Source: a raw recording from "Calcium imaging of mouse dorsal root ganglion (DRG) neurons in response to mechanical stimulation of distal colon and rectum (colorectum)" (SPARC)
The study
The authors image calcium in mouse dorsal root ganglia (DRG) kept ex vivo and still connected to the distal colon and rectum (colorectum). They apply distension, fluid flow along the lining (mucosal shear) and chemicals to the colorectum, to characterise its sensory neurons and locate them in the ganglia.

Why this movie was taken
It is one of many routine recordings across ganglia, animals and stimuli, not chosen for what it shows. This is an L1 DRG of a male mouse, 17.2 weeks, saline group. VGLUT2 sensory neurons express GCaMP6f (brighter when calcium rises); only a small share of a ganglion's neurons serve the colon. The stimulus, read from the file name, is probably graded distension (15 to 60 mmHg steps); onset times are not recorded. Widefield, 175 frames over about 35 s (timed from this mouse's other recordings), one frame kept in 12, so brief events can be missed. Scale unknown. Top: fluorescence as deposited, reduced in size. Bottom: same field, aligned, each spot's rise over baseline relative to its surroundings (black none, white 4%), lightly smoothed. It hides field-wide changes; focus shifts, movement or debris can light it up, and rings or crescents are probably dust.

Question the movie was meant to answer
Do any neurons in this ganglion change their calcium signal during the recording, and if so which, when and how?

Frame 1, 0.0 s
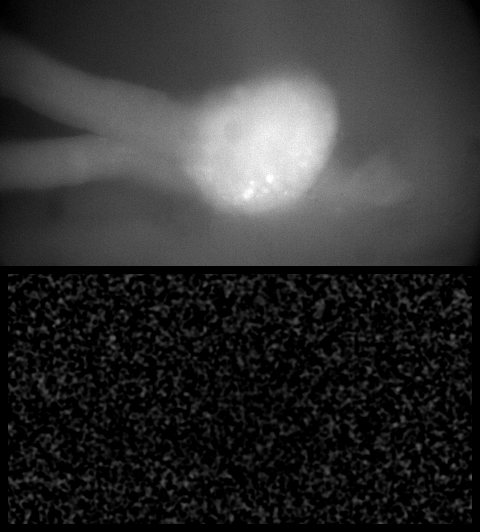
The L1 dorsal root ganglion holds the cell bodies of sensory neurons, each normally sending one axon branch toward the periphery and another into the spinal cord. Here the ganglion is a bright, rounded body with two nerve trunks joining on one side and a fainter stump opposite; which is root and which is peripheral nerve cannot be told from the frame. In colonic afferents, stretch of the gut wall opens mechanosensitive channels in the endings, and the resulting spikes travel to the ganglion. Spikes that invade the soma open voltage-gated calcium channels, so GCaMP6f brightens. Graded distension, if that is the stimulus, would test which somata are recruited and at what pressure, probably only a few.

At this moment no neuron shows a calcium rise: the rise map holds only fine speckle, no stronger over the ganglion than outside it. The ganglion's diffuse glow is probably resting GCaMP6f fluorescence summed from many out-of-focus somata, plus autofluorescence. A small cluster of bright spots near one margin, between the trunks and the stump, stands out already. These may be somata with high expression, raised resting calcium from injury or ongoing firing, or autofluorescent deposits; brightness alone does not make them responders.

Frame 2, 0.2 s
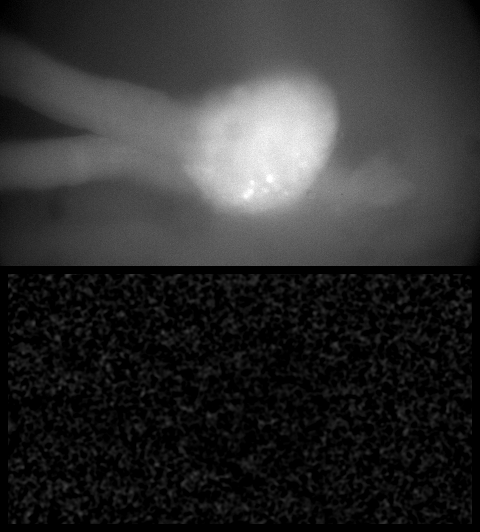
The neurons stay at rest over this 0.2 s: no soma in the ganglion gains calcium, and the rise map still holds only fine speckle, slightly weaker than before and not gathered into any cell-sized spot. The bright spots near the margin keep their places and relative brightness without a matching rise, so they show no new calcium entry. That fits steady resting fluorescence or autofluorescence, though so short an interval cannot tell these apart.

GCaMP6f generally brightens within tens to hundreds of milliseconds of a spike burst, so a strong volley invading a soma in focus could already have begun to show. Its absence suggests either that the colorectum has not yet been stimulated or that no colonic neuron in view is firing enough to be seen. Single spikes, or cells deep in the ganglion, could still go undetected.

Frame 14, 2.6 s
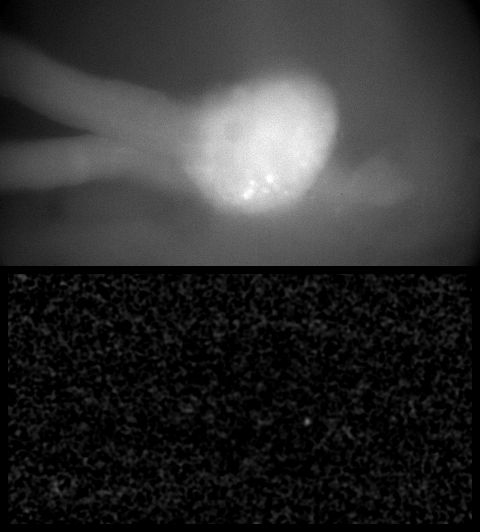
One neuron has probably taken up calcium. Inside the ganglion, near the margin facing the stump, a compact spot is barely above the speckle at 1.8 s, visible by 2.0 s, clear at 2.2 s and at its strongest by 2.6 s. Its centre is then roughly 3% brighter than its surroundings, the largest local rise in the ganglion. It spans about a thirtieth of the ganglion's width, consistent with one small soma or part of one.

Such a ramp over about half a second would fit a train of spikes invading the soma, each opening calcium channels before GCaMP6f can decay. The true rise in that cell may be larger, since out-of-focus glow dilutes it. Whether this is a colonic afferent answering distension or spontaneous firing cannot be told without the onset time. Faint streaks appear along the nearby ganglion edge, but the field barely moves and the small bright spots do not rise with it, so a shift is an unlikely cause. The bright marginal cluster brightens slightly and diffusely around 0.8 to 1.0 s, then eases; it does not form a separate responding soma.

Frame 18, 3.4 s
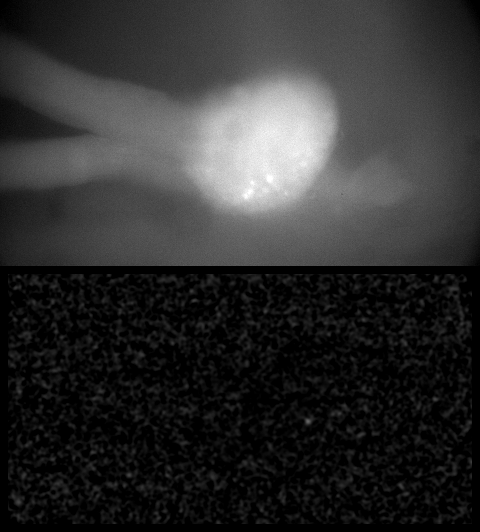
The neuron near the stump-facing margin holds its calcium close to the peak for most of this interval. Its signal is nearly level from 2.6 to 3.2 s and only starts to ease at 3.4 s, always in the same small spot. A plateau of nearly a second suggests that spikes keep arriving about as fast as pumps and mitochondria clear calcium, rather than one short volley followed at once by decay. This persistence strengthens the case for a real soma response. A brief spontaneous burst, a rapidly adapting afferent or the start of a longer distension response could all look like this so far. The small bright spots keep about the same sharpness, so focus does not readily explain the signal.

At the ganglion's border with the trunks, a weaker, elongated spot is clearest at 2.8 and 3.0 s. That site has been slightly raised since the first second and lies on a structural edge, so dust or a small shift is likelier there than a second responding neuron. The other neurons remain quiet.

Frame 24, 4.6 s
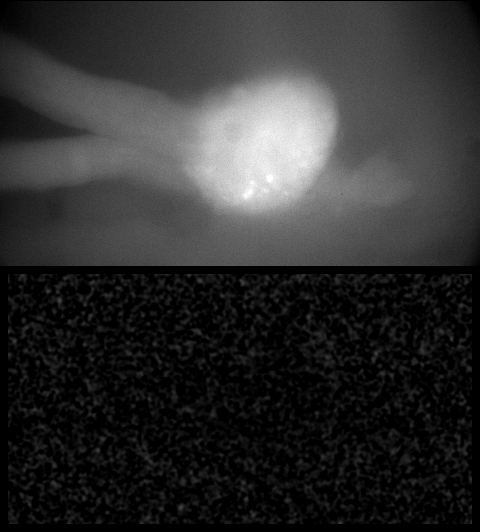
The neuron near the stump-facing margin has returned to baseline: its signal is still clear at 3.6 s, then drops to the speckle by 3.8 to 4.0 s and stays there through 4.6 s. Counting from about 2.0 s, the event lasted some 1.7 s, with a rise, a plateau of nearly a second and a fall over about half a second. That course suits a spike burst that stops, after which pumps and buffers clear the soma while GCaMP6f unbinds.

It argues against firing sustained through a pressure step; in related work on mouse colorectal afferents the steps lasted 5 s (PMC6513768). A rapidly adapting response remains possible, and would not be odd for this ganglion's level: mesenteric afferents, about half of the splanchnic supply, often adapt rapidly to distension (PMC6288476). Spontaneous firing is equally possible. Over the fade, the sharpness of the small bright spots changes no more than its usual flicker, so defocus is a weaker explanation. No other neuron shows a localised rise that lasts.

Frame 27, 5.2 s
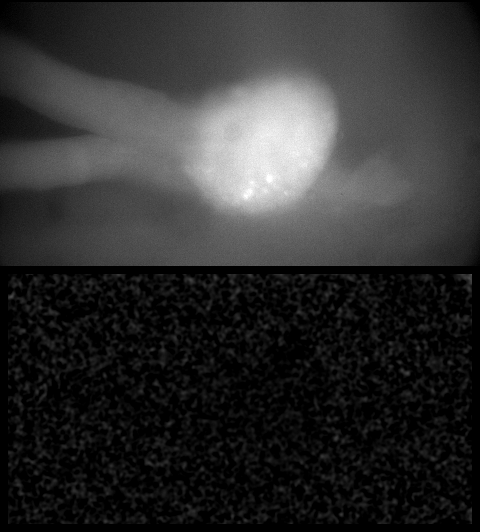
The neurons are quiet over this 0.6 s: no soma gains calcium, and the rise map holds only speckle, no stronger over the ganglion than outside it. The neuron near the stump-facing margin stays at baseline, so it has not fired a second burst large enough to see. Its silence adds a little to the case against a steadily firing, slowly adapting afferent, though it cannot separate spontaneous activity from a brief response to a stimulus of unknown timing.

The ganglion shifts very slightly sideways around 4.8 to 5.2 s, and neither that neuron's site nor the bright marginal spots produce a cell-sized rise. Such a small shift therefore does not by itself create a signal like the earlier one. The steadiness of the bright spots still fits resting GCaMP6f fluorescence or autofluorescence.

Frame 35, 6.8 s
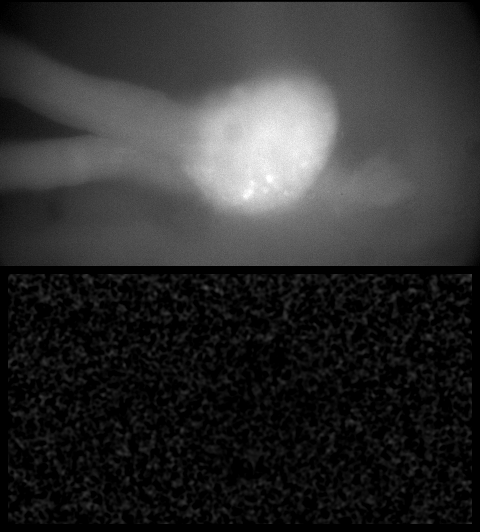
A second neuron may have taken up calcium briefly. Just inside the bright marginal cluster, a tiny spot stands slightly above the speckle from 6.0 to 6.4 s, about a percent brighter than its surroundings, and is almost gone by 6.6 to 6.8 s. A few spikes followed by calcium clearance would suit such a course, and in other work GCaMP6f in mouse ganglion somata can report single action potentials (PMC6513768). Yet the rise is only a little stronger than the largest noise elsewhere in the ganglion, so on its own it is a weak candidate.

The neuron near the stump-facing margin has been silent for about 3 s since its signal faded, so its earlier rise is not part of rapid, regular bursting. If a pressure step is being held now, it is driving no sustained firing in view; equally, the colorectum may be between steps. The bright marginal spots keep their places without any localised rise of their own.

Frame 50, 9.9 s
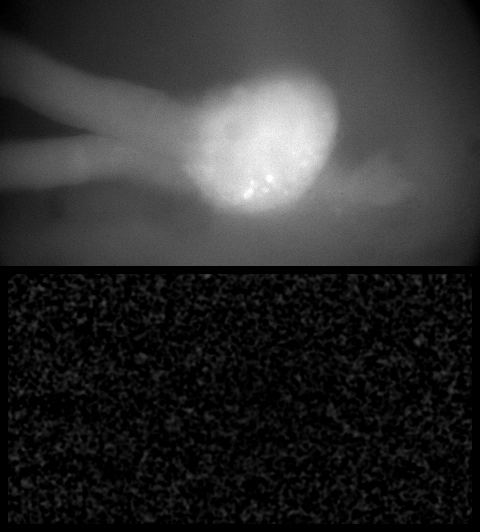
The neuron just inside the bright marginal cluster probably takes up calcium again. Its spot reappears at 7.1 s, holds from 7.3 to 7.9 s and fades by about 8.5 s, roughly a percent above its surroundings and stronger than any other site in the ganglion at that time. Two brief rises at exactly the same place, about a second apart, make chance speckle unlikely and suit low-rate or intermittent firing. From 8.5 to 9.9 s it is quiet.

The neuron near the stump-facing margin has now been silent for about 6 s. Neither cell shows a steady rise lasting a whole pressure step. In other work colorectal afferents near threshold fire only a few spikes during a stimulus seconds long (PMC6513768), so weak, brief signals do not rule out a distension response, but nothing here ties them to one. The bright marginal spots give no rise of their own; they soften a little toward 9.9 s, with a small displacement of the ganglion.

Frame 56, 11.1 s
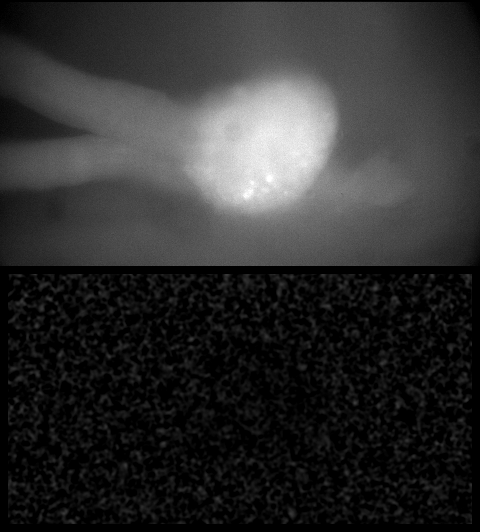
The ganglion's neurons are at rest for this 1.2 s. The neuron near the stump-facing margin has been silent for just over 7 s, and the weaker candidate just inside the bright marginal cluster also stays in the speckle, so neither is firing continuously at a rate that would show.

The ganglion is displaced very slightly through most of this interval, and some small marginal spots look softer. A faint patch flickers at the border with the trunks, on a structural edge, but neither candidate neuron lights up. Movement can therefore raise the map at edges, yet this one does not reproduce the compact rises seen earlier, which mildly favours calcium entry for those. The bright marginal spots show no localised rise beyond this displacement. That fits stable resting GCaMP6f or autofluorescence, although constant firing already part of the baseline would look the same. Without the onset time, this silence cannot distinguish an unstimulated gut from a step below these neurons' threshold.

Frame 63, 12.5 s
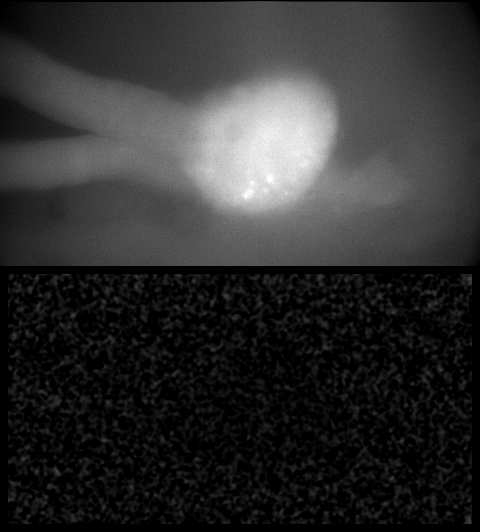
The ganglion's neurons stay essentially at rest for another 1.4 s: no soma stands clear of the speckle. The neuron near the stump-facing margin has now been silent for almost 9 s since its signal faded. The weaker candidate just inside the bright marginal cluster brightens slightly toward 12.5 s, but too little to separate from noise in single moments.

The small displacement of the ganglion has passed, and the marginal spots are crisper again at 12.5 s, without a localised rise in any of them. The stump-facing neuron therefore stays dark both when the field is shifted and when it settles back, so its earlier signal is hard to explain by small shifts of this kind; a larger change in depth cannot be excluded. Recruitment by distension is still not evident.

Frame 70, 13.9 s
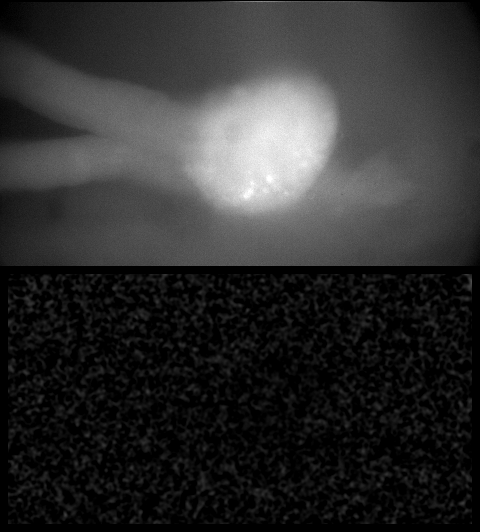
The ganglion's neurons stay close to rest for another 1.4 s. The small brightening of the candidate just inside the bright marginal cluster does not grow and is gone by 13.3 s. The site of the stump-facing neuron, dark for about 9 s, lifts by about half a percent from 13.1 to 13.9 s. That is no larger than the strongest noise elsewhere in the ganglion, so it is at most a hint of a few spikes there and not a second event.

The small bright spots near the margin keep their sharpness and show no localised rise, so there is no sign of new calcium entry in them. The speckle is weakest over the ganglion because the glow there is bright, but that same out-of-focus glow dilutes a soma's percentage rise. The quiet therefore argues against strong firing in focused neurons, but not against weak firing or activity in deeper cells. No distension-driven recruitment is visible so far.

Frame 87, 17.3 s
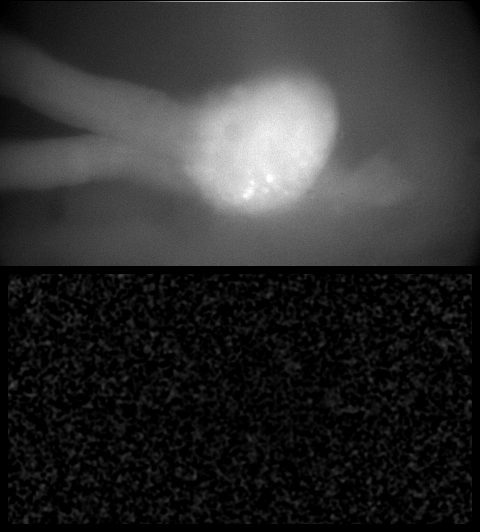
The neuron just inside the bright marginal cluster probably begins another calcium rise at the end of this interval. Its site is dark from 13.9 to 16.3 s, then brightens from 16.5 s and reaches most of a percent by 16.9 to 17.3 s. It is the same spot that rose at about 6 and 7.5 s, and renewed intermittent firing is the simplest neuronal reading. The stump-facing neuron's faint lift fades back into the speckle by about 16 s.

At 17.3 s a faint, diffuse patch with a short streak appears along the ganglion's edge beside the stump. It is barely above the speckle and not cell-shaped, so a slight shift at this steep brightness edge is likelier than calcium entry. The same shift could touch the map elsewhere, but the rise inside the cluster started earlier and is compact. It is too weak and too short so far to show firing held through a pressure step.

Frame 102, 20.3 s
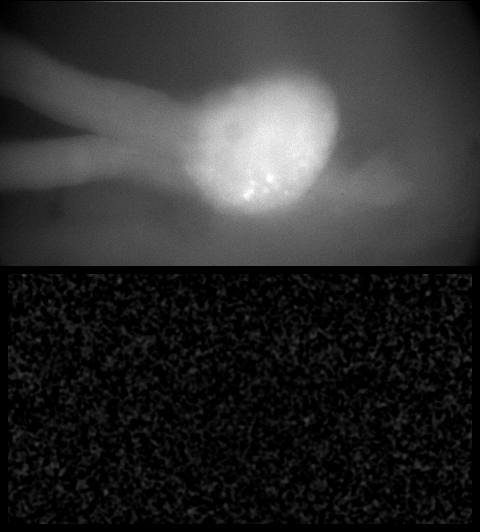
Both candidate neurons show raised calcium in this interval. The neuron just inside the bright marginal cluster holds its weak rise until about 18.5 s, dips, and lifts again briefly at 19.3 to 19.7 s. The stump-facing neuron, with no clear event since 3.8 s, then brightens at its original spot: clear from 19.1 to 19.5 s, lower at 19.7 to 20.1 s and still above the speckle at 20.3 s. Its rise is about half to two thirds of the first, yet it is the strongest site in the ganglion at that time. A second, smaller burst of spikes is the likeliest cause, since noise would not favour exactly that place for a second.

A diffuse patch in another part of the ganglion lights up with a streak at 19.1 to 19.3 s, so a slight shift may contribute. The bright marginal spots show no rise. The two cells overlap only partly and neither holds a steady level, so this is not clear joint recruitment by a pressure step.

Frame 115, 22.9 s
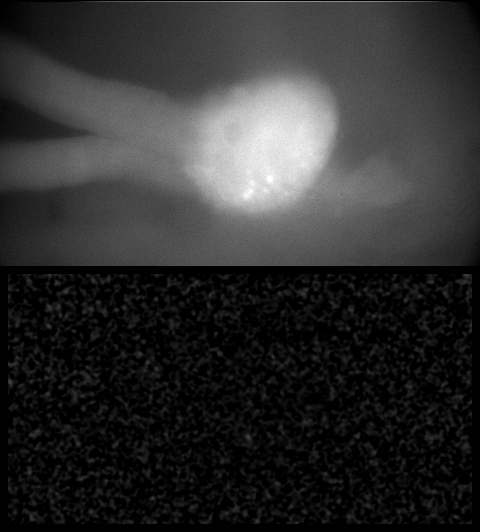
The stump-facing neuron's second, smaller calcium rise comes to an end. It is still visible at 20.4 and 20.6 s and sinks toward the speckle by 21.0 s, so the event lasted about 1.5 to 2 s, similar in length to the first. A rise of that length followed by a fall of under half a second suits a burst that stops, with calcium then cleared. A faint flicker at the same place at 22.8 s is too short to count.

The neuron just inside the bright marginal cluster returns to baseline by 20.6 s, then brightens slightly from about 22.4 s and reaches nearly a percent at 22.9 s, the start of what may be another rise. The sharpness of the marginal spots is the same at 22.9 s as at 20.3 s, so refocusing is not an obvious cause. Two neurons that each rise and fall more than once, on their own schedules, look more like sparse intermittent firing than recruitment held by one distension step.

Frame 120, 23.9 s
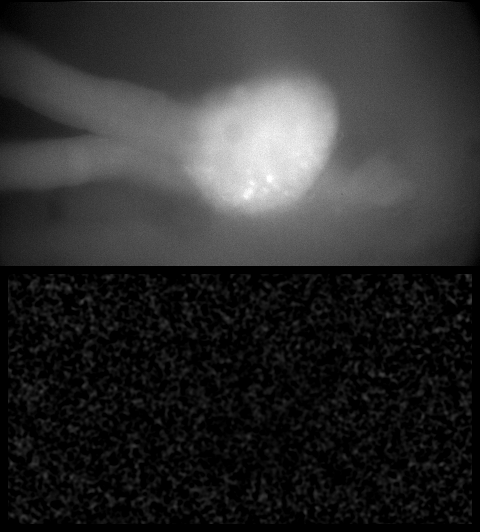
The neuron just inside the bright marginal cluster takes up calcium again, in its clearest rise so far. Its spot is steady at about a percent from 22.9 to 23.7 s, weakens by 23.9 s and stays in one place throughout, which speckle would not do. It is the strongest site in the ganglion during this second.

A short spike burst, followed by calcium clearance and GCaMP6f decay, would give this course, and it matches the brief, weak rises at the same spot near 6, 7.5 and 17 to 18 s. The marginal spots and the dark rounded patch keep their sharpness as the signal fades, so a passing focus change is not the better explanation, although a small change in depth that affects only this cell cannot be excluded. Its brevity does not suggest a slowly adapting stretch afferent under held pressure. The stump-facing neuron and the others show no lasting rise.

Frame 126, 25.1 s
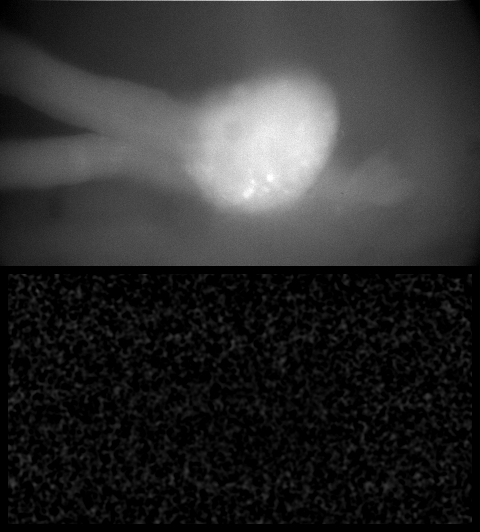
The ganglion's neurons are close to rest over this 1.2 s. The neuron just inside the bright marginal cluster drops into the speckle by 24.1 s; a faint lift at 24.6 to 24.8 s does not build, so its last clear rise stays at about a second, as a short burst followed by calcium clearance could produce. The stump-facing neuron has been quiet since its second, smaller rise ended at about 21 s.

Each of the two cells has now risen more than once, for one to two seconds at a time and mostly out of step with the other. Nothing here looks like neurons being recruited together and held active by a pressure step. Sparse spontaneous firing is probably the simplest neuronal explanation, but brief onset responses cannot be ruled out without stimulus times.

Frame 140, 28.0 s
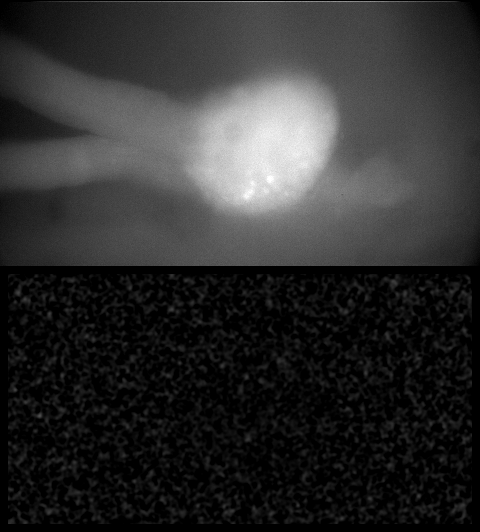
The neuron just inside the bright marginal cluster takes up calcium again. Its spot is near the speckle at 27.0 s, builds from 27.2 s, is clear at 27.4 to 27.6 s at about a percent, and is weaker but present at 28.0 s. Another spike burst, followed by partial calcium clearance and GCaMP6f decay, would produce this. It comes about 4 s after the previous clear rise at the same place, which suits sparse, intermittent firing.

The field is jolted for a moment at 25.1 s and the marginal spots look softer then, but the candidate does not light up with that jolt, and its rise starts 2 s later. Small shifts and blurring of the size seen here would change this spot by only about a tenth of a percent, so they do not explain it well; a change in depth remains possible. The stump-facing neuron stays quiet, and no soma yet shows the lasting rise expected of a slowly adapting stretch afferent during a held pressure step.

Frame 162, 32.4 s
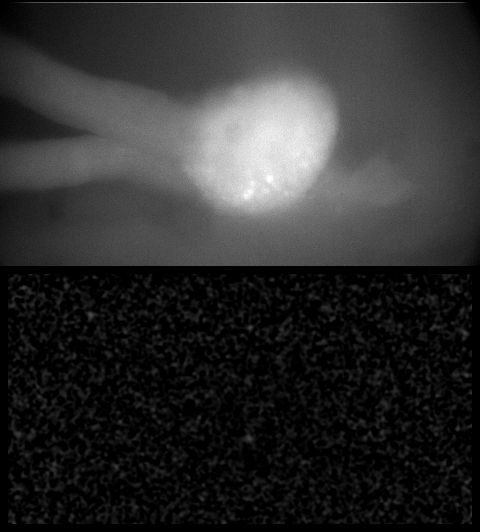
The neuron just inside the bright marginal cluster now holds raised calcium for several seconds. After 28.0 s its spot does not fall back: it climbs from 28.6 s, is clear from 28.8 to 30.4 s, dips modestly at about 31.0 s, recovers at 31.6 to 32.0 s and is somewhat lower, but present, at 32.4 s. It stays about a percent above its level at 26 s throughout, the most persistent rise in the recording so far, and the small spot can now also be picked out in the fluorescence itself.

Repeated spike bursts, each adding calcium before the last is cleared, could produce this course. It would suit a shift from intermittent to more continuous firing, or a slowly adapting stretch afferent at a held pressure; without stimulus times these cannot be separated. The other bright spots keep their sharpness and do not rise with it, and measured shifts are far too small to account for it, so calcium entry is likelier than a focus change. The stump-facing neuron and the others stay quiet.

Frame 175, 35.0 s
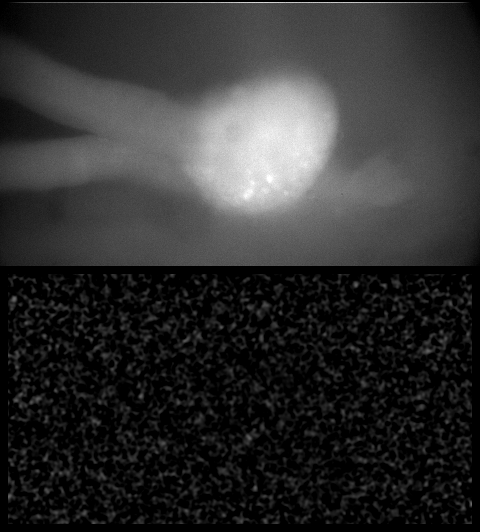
The neuron just inside the bright marginal cluster holds raised calcium to the end. Its spot is clear at 32.8 to 33.4 s, dips modestly at 33.8 s, returns at 34.2 to 34.4 s and eases by 34.8 s. At 35.0 s the speckle strengthens both on and off the ganglion, an end-of-recording effect, but the cell's own brightness is unchanged, so there is no sign that its calcium is clearing.

The rise has now lasted over 6 s without returning to baseline. Compared with the first second and a half of the recording, the centre of the spot is some 3% brighter relative to its surroundings, as large as the stump-facing neuron's early burst. Repeated bursts topping up calcium could sustain it, as could a slowly adapting afferent under held pressure. A change in depth is not excluded, but no neighbouring spot changes with it.

The stump-facing neuron and the others stay quiet. Overall, two somata change: one rises early and again, smaller, at about 19 to 20.5 s; the other rises repeatedly and ends in a sustained rise. Neither can be assigned to distension without stimulus times.

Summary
The L1 ganglion holds sensory neuron somata whose peripheral axons can carry spikes in from the colorectum. Spikes that invade a soma open calcium channels and brighten GCaMP6f, and the signal fades as calcium is cleared. Here almost all neurons in view stayed at rest, and two probably changed.

One, near the stump-facing margin, took up calcium from about 2.0 s, held a plateau of nearly a second at roughly 3% above its surroundings, and was back at baseline by about 3.8 s, as a spike burst would produce. It rose again, about half to two thirds as strongly, from 19.1 to 20.6 s.

The other, just inside the bright marginal cluster, rose by about a percent several times for one to two seconds (6.2, 7.3 to 7.9, 16.7 to 18.5 and 22.9 to 23.7 s), then from 27.2 s into a fluctuating rise that lasted to the end. Repeated bursts that merge could sustain this. The bright marginal spots kept their places without matching rises.

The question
Yes, probably two neurons, though neither can be called a distension responder. The stump-facing neuron shows a clear rise and fall (2.0 to 3.8 s, strongest at 2.6 s) and a weaker one at 19.1 to 20.6 s. The neuron inside the marginal cluster shows brief rises from 6 s onward and a sustained one from 27.2 s, clearest at 28.8 to 30.4 s and 32.8 to 34.4 s; by then it is some 3% brighter than at the start. Frames such as 5.2, 11.1 and 25.1 s show the quiet ganglion. Measured sideways shifts and blurring are too small to explain either signal, but a change in depth cannot be excluded, and the brief rises at 6.2 s and 19 to 20 s are close to the noise. Silence elsewhere does not exclude weak, brief or deep activity.

In an L6 ganglion of another mouse recorded during graded distension, several neurons rise and fall together in four plateaus of about 4 to 5 s. No such shared pattern appears here, and onset times are missing.

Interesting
First, the neuron inside the marginal cluster may be active without distension. In this ganglion's same layer recorded with shear flow, the same spot starts bright, fades over about 10 s and climbs again after 27 s. Spontaneous, irregular firing would explain both recordings; so would a muscular-mucosal afferent, a class that answers both stimuli (PMC6513768). Confidence is moderate that the cell is active, low about why. Recording with no stimulus, then blocking the nerve, would separate these; lidocaine on the nerve has been used that way in other ganglia (PMC11017743).

Second, the two cells differ in time course: isolated bursts of under two seconds against repeated bursts that become sustained. They could be phasic and slowly adapting or intermittent types. Many splanchnic afferents of the mesenteric class adapt rapidly to distension (PMC6288476), so brief rises alone do not exclude a gut response. Confidence is low with one cell each; logging pressure, keeping every frame and repeating steps would test it.

Third, a few marginal spots stay far brighter than their surroundings without convincing calcium changes. They could be somata with high GCaMP6f expression or raised resting calcium, perhaps after dissection injury, or autofluorescent deposits. Their steadiness is fairly sure; their identity is not. A second excitation band, a viability dye and a high-potassium challenge would separate these.

